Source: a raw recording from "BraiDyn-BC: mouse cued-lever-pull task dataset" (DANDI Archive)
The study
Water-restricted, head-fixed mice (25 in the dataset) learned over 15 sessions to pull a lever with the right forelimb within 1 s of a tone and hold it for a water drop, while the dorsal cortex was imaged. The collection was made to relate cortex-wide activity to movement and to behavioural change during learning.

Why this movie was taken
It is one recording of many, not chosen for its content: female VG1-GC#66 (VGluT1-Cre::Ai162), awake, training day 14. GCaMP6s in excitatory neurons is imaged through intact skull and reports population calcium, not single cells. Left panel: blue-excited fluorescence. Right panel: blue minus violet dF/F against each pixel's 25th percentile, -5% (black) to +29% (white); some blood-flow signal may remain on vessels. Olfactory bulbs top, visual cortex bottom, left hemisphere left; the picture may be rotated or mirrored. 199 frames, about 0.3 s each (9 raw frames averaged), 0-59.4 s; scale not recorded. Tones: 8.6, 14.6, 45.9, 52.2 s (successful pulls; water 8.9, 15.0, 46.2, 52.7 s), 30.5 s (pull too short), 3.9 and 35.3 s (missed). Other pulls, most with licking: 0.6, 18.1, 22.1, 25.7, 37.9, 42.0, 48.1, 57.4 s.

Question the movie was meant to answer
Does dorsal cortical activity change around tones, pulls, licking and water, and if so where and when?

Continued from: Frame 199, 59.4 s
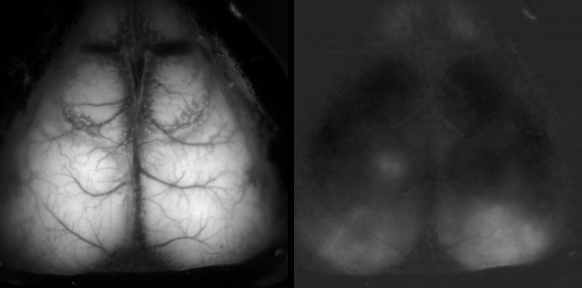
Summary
Excitatory neurons across dorsal cortex switch between near-silence, posterior bursts and broad sensorimotor activity, probably through shared thalamic, callosal and neuromodulatory drive. Around the 0.6 s pull, left sensorimotor cortex dominates, fitting right-forelimb control and feedback. An uncued state led by left visual cortex follows at 6.0-6.9 s, with raised body load. In the rewarded trials (8.6, 14.6, 45.9, 52.2 s), frontal, lateral and limb areas activate on both sides within about 1 s of the tone, and in three of them retrosplenial cortex rises first (8.7, 14.4, 52.2 s). Central-medial patches, probably limb or trunk cortex, persist while the lever is held, then usually halve about 1 s after release (11.1, 17.7 s). The failed pull near 30.5 s and untoned pulls recruit similar areas for as long as their shorter or equal holds; even the 18.1 s pull doubles limb activity. Visual and retrosplenial cortex often activate in a still mouse without a logged event (29.4, 34.2, 37.2 s). Near-silence often follows activity (27.9, 50.4 s), and the recording ends in another posterior state (59.4 s).

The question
Partly. Dorsal cortical activity changes around most pulls: frontal, lateral and limb cortex rises on both sides within about 1 s (9.3, 15.0, 30.9, 38.7, 46.5, 52.8 s), with limb cortex lasting longest (10.8, 47.7, 55.8 s). Left bias is clear around 0.6 s, early after 37.9 s and at lever release in the first two rewarded trials (10.2, 16.8 s), but the right leads at 9.3-9.6 s and bias is weak elsewhere. Missed tones (3.9, 35.3 s) evoke no comparable sensorimotor response. On this mouse's training day 6, eleven missed tones likewise changed sensorimotor cortex by only about 3% or less within 1 s, so a tone without a pull appears insufficient. Tone, pull and water fall within about 0.6 s in each success, and most other pulls include licking, so their contributions cannot be separated. Uncued states, slow GCaMP6s decay, 0.3 s averaging and few trials also prevent a clear answer.

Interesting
1. Limb cortex follows movement rather than water: across 2 s bins it tracks body load closely (rank correlation about 0.9; visual cortex only 0.3-0.4). The rewarded 1.3 s hold at 8.8 s and the unrewarded 1.4 s hold at 37.9 s last nearly equally, to half-peak 2.3 and 2.1 s after onset. Confidence is moderate: trials are few, and on day 12 rewarded responses outlast release longer, alongside longer licking. Omit water on random successes and track limbs and tongue.

2. Posterior and limb cortex can be opposed: visual cortex is active while limb cortex is suppressed or silent at 34.2, 37.2 and 51.3 s, when body load is only 0.1 of average. This could reflect competing network states at rest. The pattern is fairly clear, but its cause and the depth of suppression are uncertain. Compare many sessions with pupil and face video, in light and darkness, then silence candidate thalamic inputs.

3. The midline sinus flashes near most pulls (15.0, 30.9, 57.6 s; barely at 22.1 s), yet is dark at strong limb activity (47.7 s). Blue fluorescence and the violet change implied by the subtraction brighten together, and in-plane image shifts stay under 0.2 pixel. A fall in venous blood or out-of-plane movement is therefore more likely than local firing, with moderate confidence; draining veins near the sinus also lose blood at locomotion onset in other mice (PMC11931294). Image sinus diameter and depth during pulls, and repeat in mice expressing calcium-insensitive GFP.

